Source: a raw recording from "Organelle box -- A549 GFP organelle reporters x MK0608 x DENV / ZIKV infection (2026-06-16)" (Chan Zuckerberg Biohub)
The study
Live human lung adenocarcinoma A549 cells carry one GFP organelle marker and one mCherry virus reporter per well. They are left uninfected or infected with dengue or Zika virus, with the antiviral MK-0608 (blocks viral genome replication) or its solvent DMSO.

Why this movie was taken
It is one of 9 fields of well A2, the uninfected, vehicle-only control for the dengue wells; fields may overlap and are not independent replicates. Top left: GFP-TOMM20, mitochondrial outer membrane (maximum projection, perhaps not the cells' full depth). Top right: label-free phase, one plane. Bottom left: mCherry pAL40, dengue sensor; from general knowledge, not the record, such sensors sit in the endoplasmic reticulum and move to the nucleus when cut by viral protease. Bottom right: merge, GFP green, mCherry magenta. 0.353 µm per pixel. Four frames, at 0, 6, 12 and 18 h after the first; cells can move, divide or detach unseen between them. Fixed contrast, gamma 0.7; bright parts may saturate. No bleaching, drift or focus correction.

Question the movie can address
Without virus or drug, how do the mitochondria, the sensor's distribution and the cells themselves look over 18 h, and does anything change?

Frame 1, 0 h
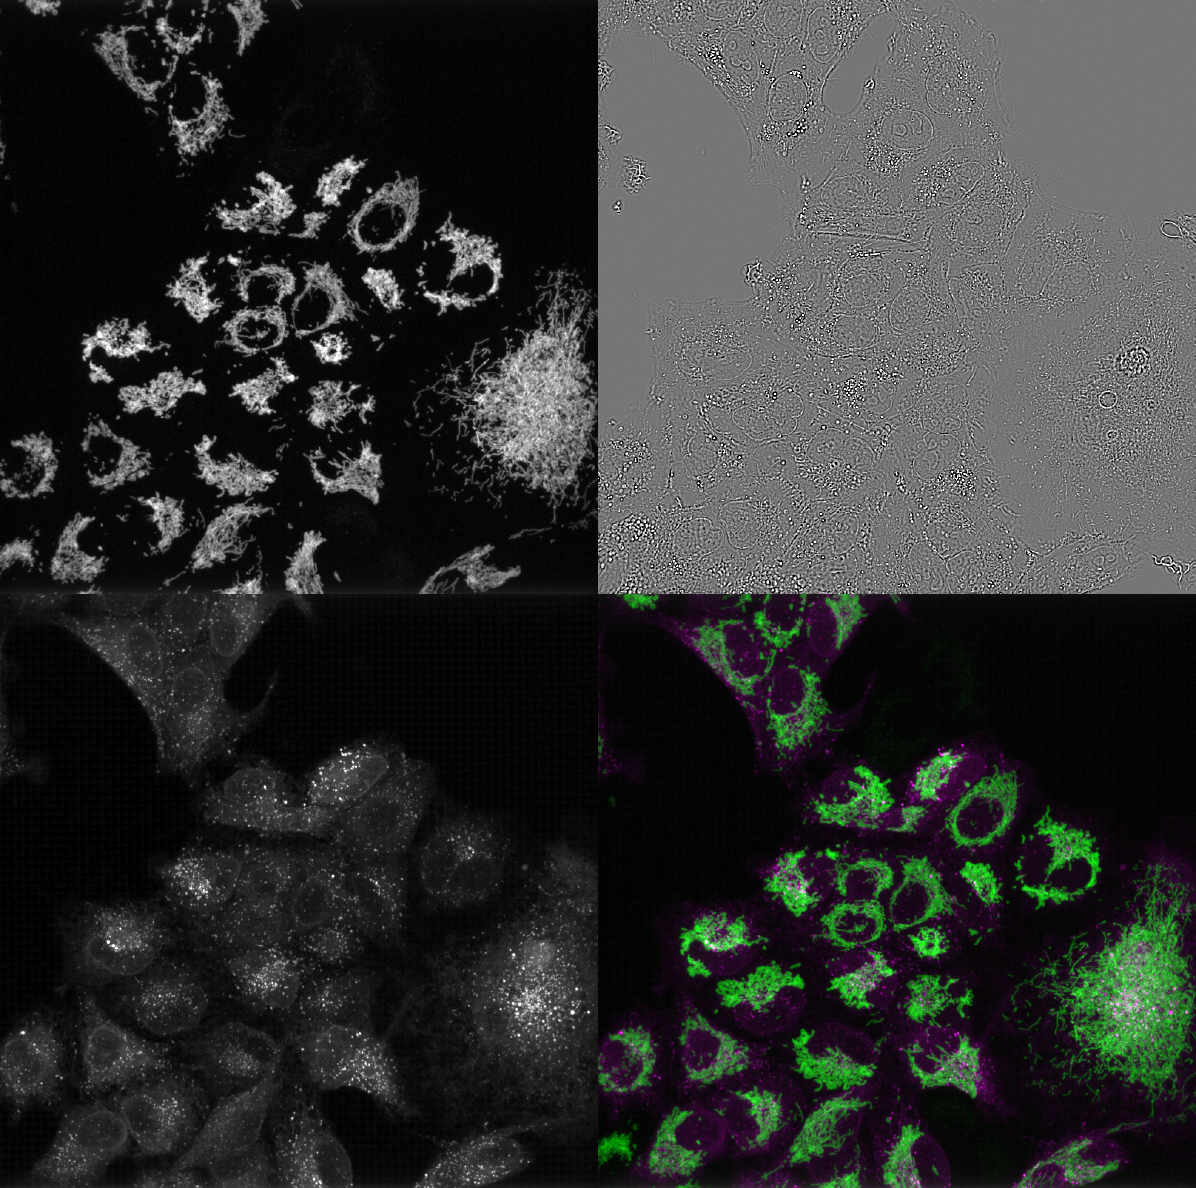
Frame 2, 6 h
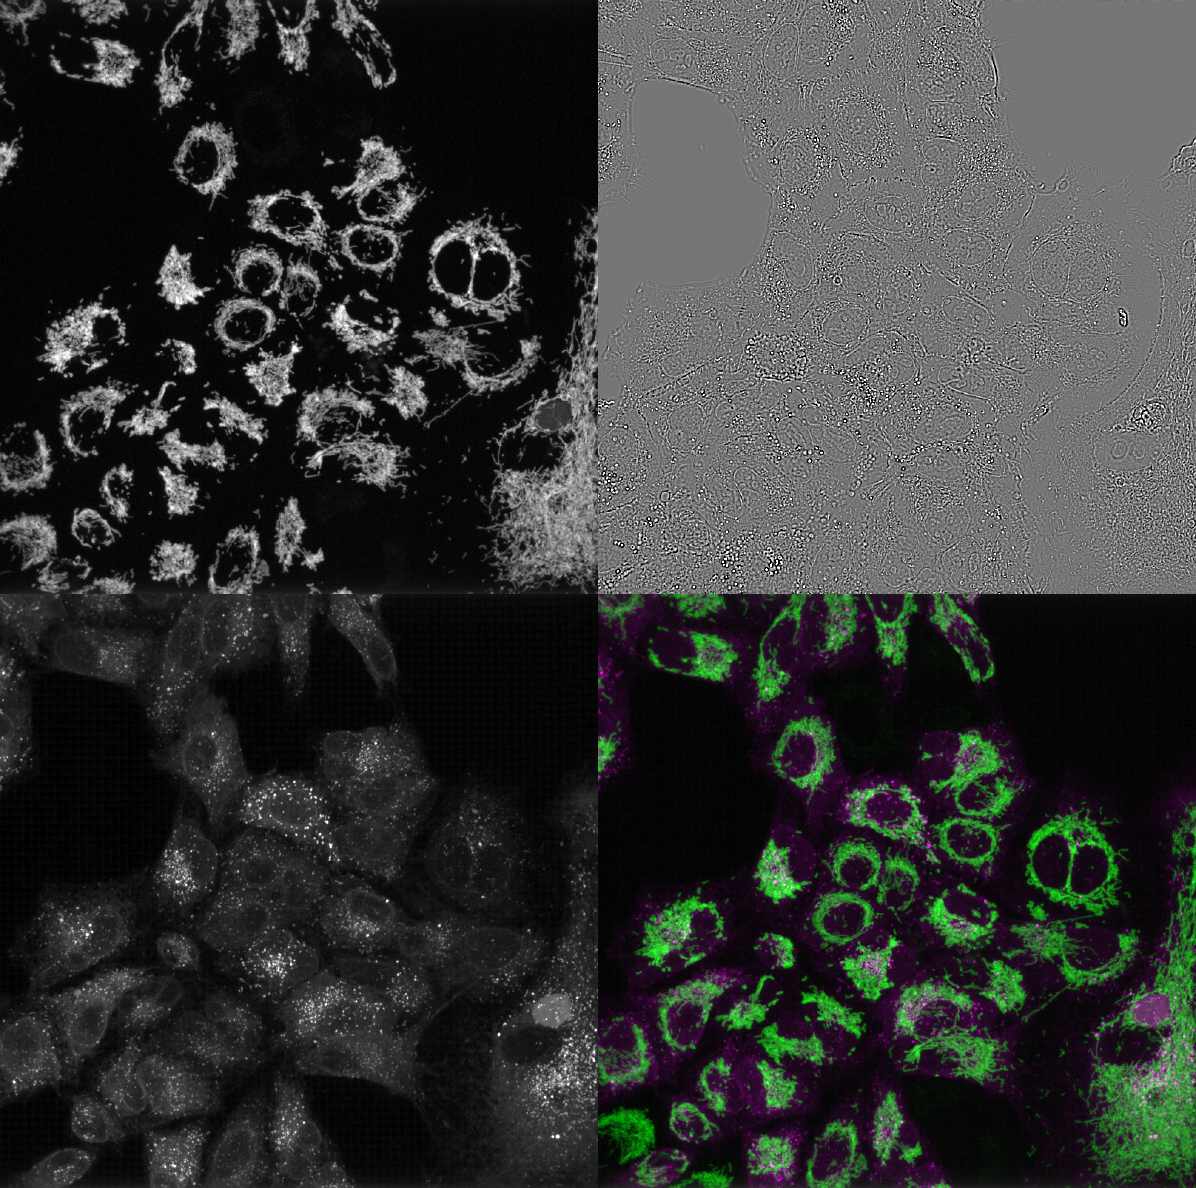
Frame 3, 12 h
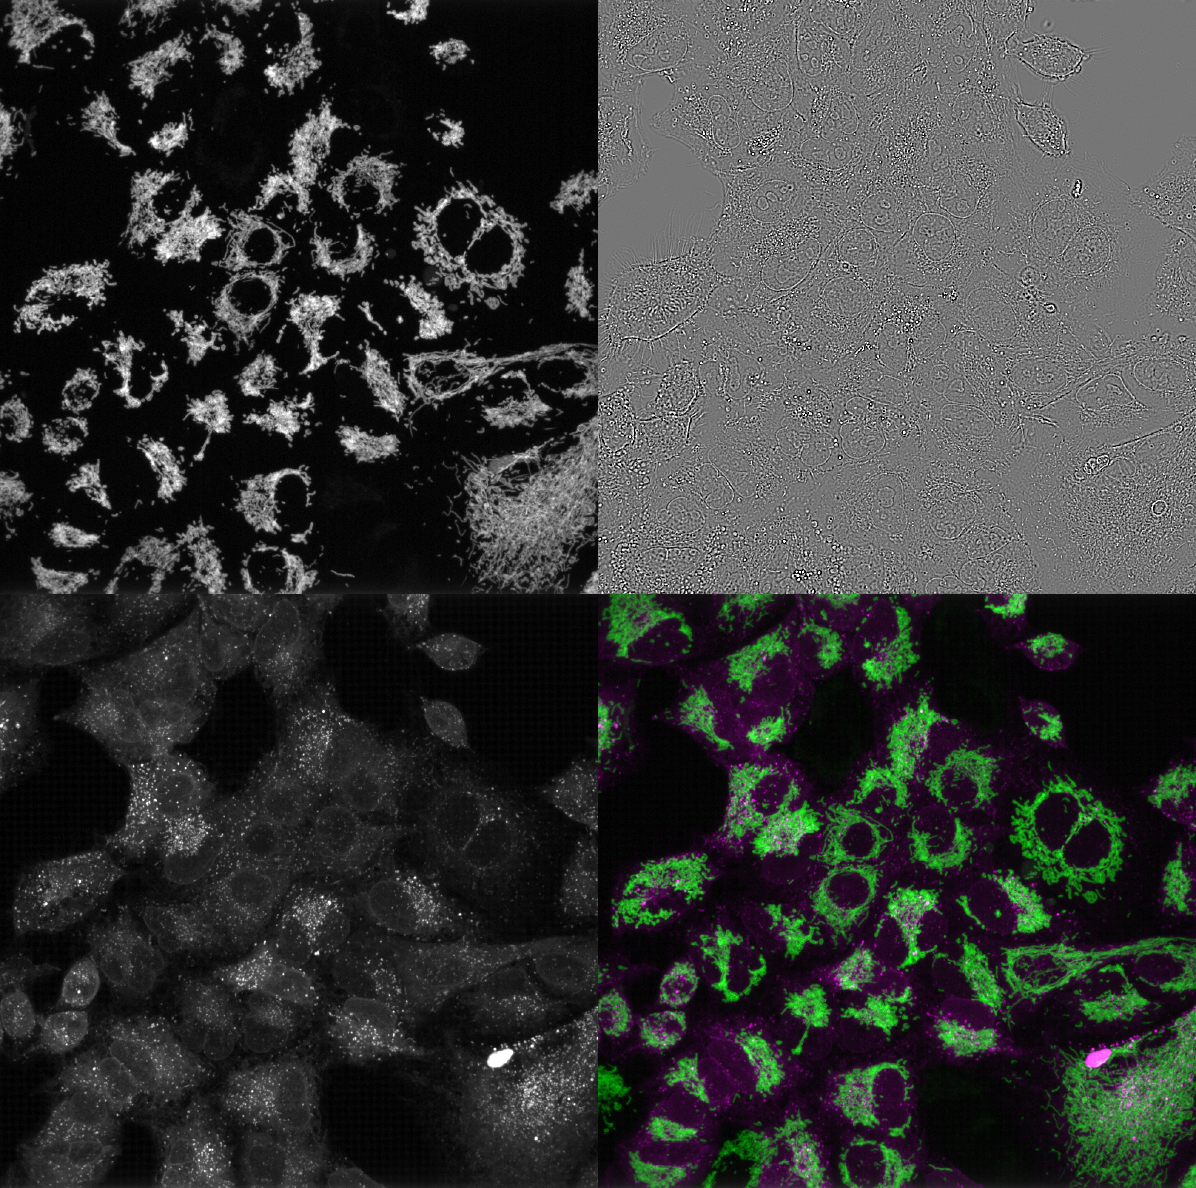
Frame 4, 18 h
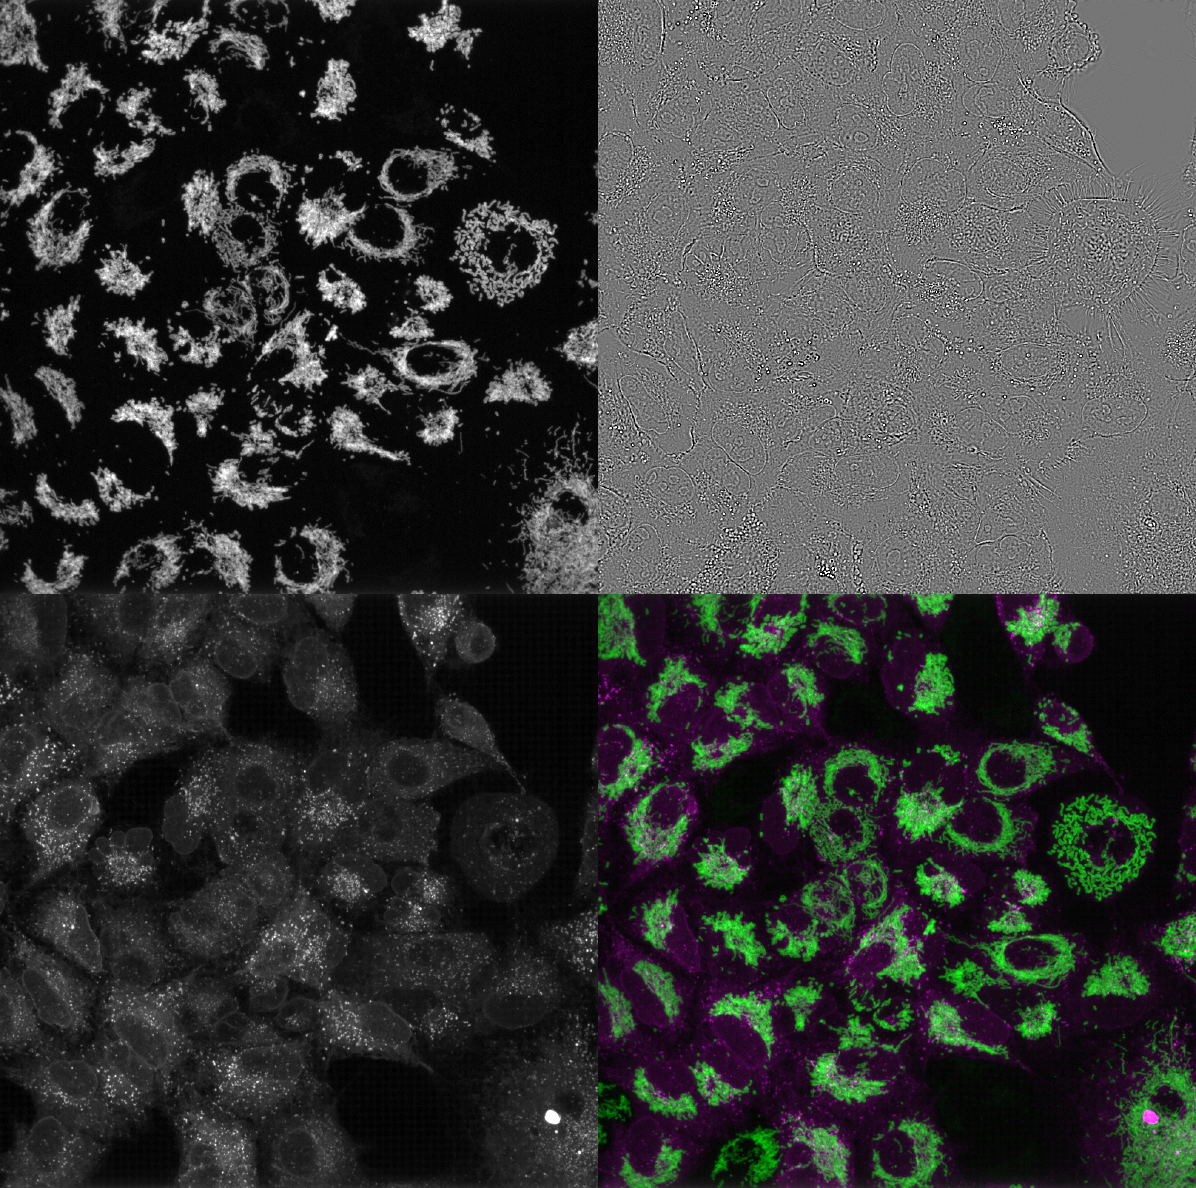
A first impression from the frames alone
A lasting binucleate cell probably enters mitosis. Seen: two adjoining nuclei at 0, 6 and 12 h, then at 18 h a round cell with no paired nuclear outlines, separated short mitochondria and retraction fibres. Known: binucleate human cells can re-enter mitosis, and their spindle may be bipolar or multipolar. Inference: this is probably mitotic rounding, which would show that the cell had not permanently left the cycle and could produce polyploid or aneuploid daughters. Neither chromosomes nor the outcome is recorded.

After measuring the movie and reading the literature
A two-nucleus cancer cell probably starts to divide
In an uninfected, drug-free culture, one lung cancer cell that had two nuclei at 0, 6 and 12 hours had rounded up by 18 hours and looked like the dividing cells in the same experiment, so it was probably starting to divide, but its chromosomes and the outcome were not filmed.

What is untested comes first. This movie has no DNA, tubulin or nuclear-envelope marker and stops at 18 h. Mitosis is therefore inferred from form, and spindle type, ploidy and daughters are unknown. It is one cell and one event.

Seen. One A549 cell in an uninfected, vehicle-only well had two adjoining nuclei at 0, 6 and 12 h, within one ring of mitochondria and one outline. At 18 h it was round with retraction fibres. Its mitochondria-free area had fallen from 389 to 178 µm². The sensor level in its cytoplasm was unchanged, but the darkest internal points dropped from 0.63-0.67 to 0.32 and 0.44 of that level, which bleaching would not do. By eye the smooth nuclear rims had gone.

One addition to the first reader. At 18 h two dark zones remain, 9.8 µm apart with a clear ridge between them. None of 7 mitotic-looking reference cells had two zones so separated. They may be two chromosome groups not yet united (inference), or nuclei not yet broken down.

Against the reading. A phase-rim score could not show loss of nuclear rims, and mitochondrial fragment length did not separate mitotic-looking from interphase cells; both failed their positive controls. An interphase binucleate cell in A_2_5 also had deep sensor minima. Of 4 binucleate or multinucleate cells followed, only this one rounded up, and none did in 5 other movies.

Could the processing have produced it? GFP is a maximum projection, so the mitochondrial strand may lie above or below the zones, and the mitochondria-free area depends on depth: rounding lifts the cell and could itself change that area. Phase is one plane, so rim loss could partly be focus. The 6 h gaps leave a small linking risk. None of these explains rounding, retraction fibres and the darker sensor zones together.

Judgement. Mitotic entry about 0.85; death, rounding with intact nuclei, and a linking error share the rest. If it is mitotic, this cell had not left the cycle for good. That says nothing about binucleate A549 cells in general.

Known already. The record reports no results. In the nearest paper opened, PMC3208627, 86-91% of induced binucleate HCT116, H1299 and HeLa cells entered mitosis; PMC5355243 followed binucleate bronchial cells into bipolar and multipolar divisions. What is left is an apparently spontaneous A549 example (22 and 25 found none), which is expected behaviour. The direct check is the archive's 3D stack and predicted nucleus channel for this field.

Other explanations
1) Dying or detaching cell, about 0.07. For: rounding; outcome unseen. Against: smooth contour, no blebs, no shrinkage, sensor cytoplasm level unchanged (34 to 39 x1000), mitochondria evenly spread. Later frames are needed to exclude it.
2) Rounding with nuclei still intact (stress, local loss of adhesion, or late G2), about 0.06. For: two dark zones with a ridge and a strand between them remain at 18 h, and the phase-rim score could not show rim loss. Against: the zones are half the area, darker, and ragged in outline.
3) Two touching cells, or a wrong link between frames, about 0.02. Against: one outline and one mitochondrial ring at 0-12 h, unusual size, and two zones persisting at 18 h.
4) Artefact of focus, saturation or projection as the whole cause: below 0.01 (inference). Neighbours in the same frame keep clear nuclei, and outline, mitochondria and sensor all change.

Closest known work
Nearest: PMC3208627 (opened). Live imaging with H2B-mCherry of binucleate cells made with cytochalasin B; 91% of HCT116, 89% of H1299 (lung) and 86% of HeLa binucleate cells entered mitosis, whatever the p53 status. Same: binucleate human cancer cell entering mitosis, seen live. Differs: induced binucleation, DNA marker, outcome scored; A549 was not among the passages read.
PMC5355243 (opened): binucleate bronchial epithelial and mesothelial cells formed by cytokinesis failure, mostly under asbestos but also in 0.92% and 7.19% of untreated divisions, followed into bipolar and multipolar divisions with aneuploid daughters.
PMC11287020 (opened): bipolar or multipolar fate of binucleate cells of several cancer lines; the word A549 was not found.
PMC13325660 (opened): spontaneous multipolar mitosis in MCF10A, often preceded by cytokinesis failure.
PMC8595210 (abstract only): mitochondria fragment in mitosis.
Left as new: only that it is an apparently spontaneous case in A549, with mitochondria seen between two separate dark zones; n = 1.

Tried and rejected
Hole segmentation also returned the background, and frame 1 gave only one nucleus; those values were discarded. Mitochondrial length by local threshold and ridge filter failed the positive control. The phase-rim score failed the positive control, so it counts neither for nor against. Phase SD is focus-sensitive. In a check, interphase nuclei gave several shallow minima each, so the number of minima alone is not a nuclear count; depth and ridge height were used. Footprints came from only 5 of the 7 references, and B_2_2's is irregular in shape. Infected wells were not opened; no frequency was calculated from 4 cells.

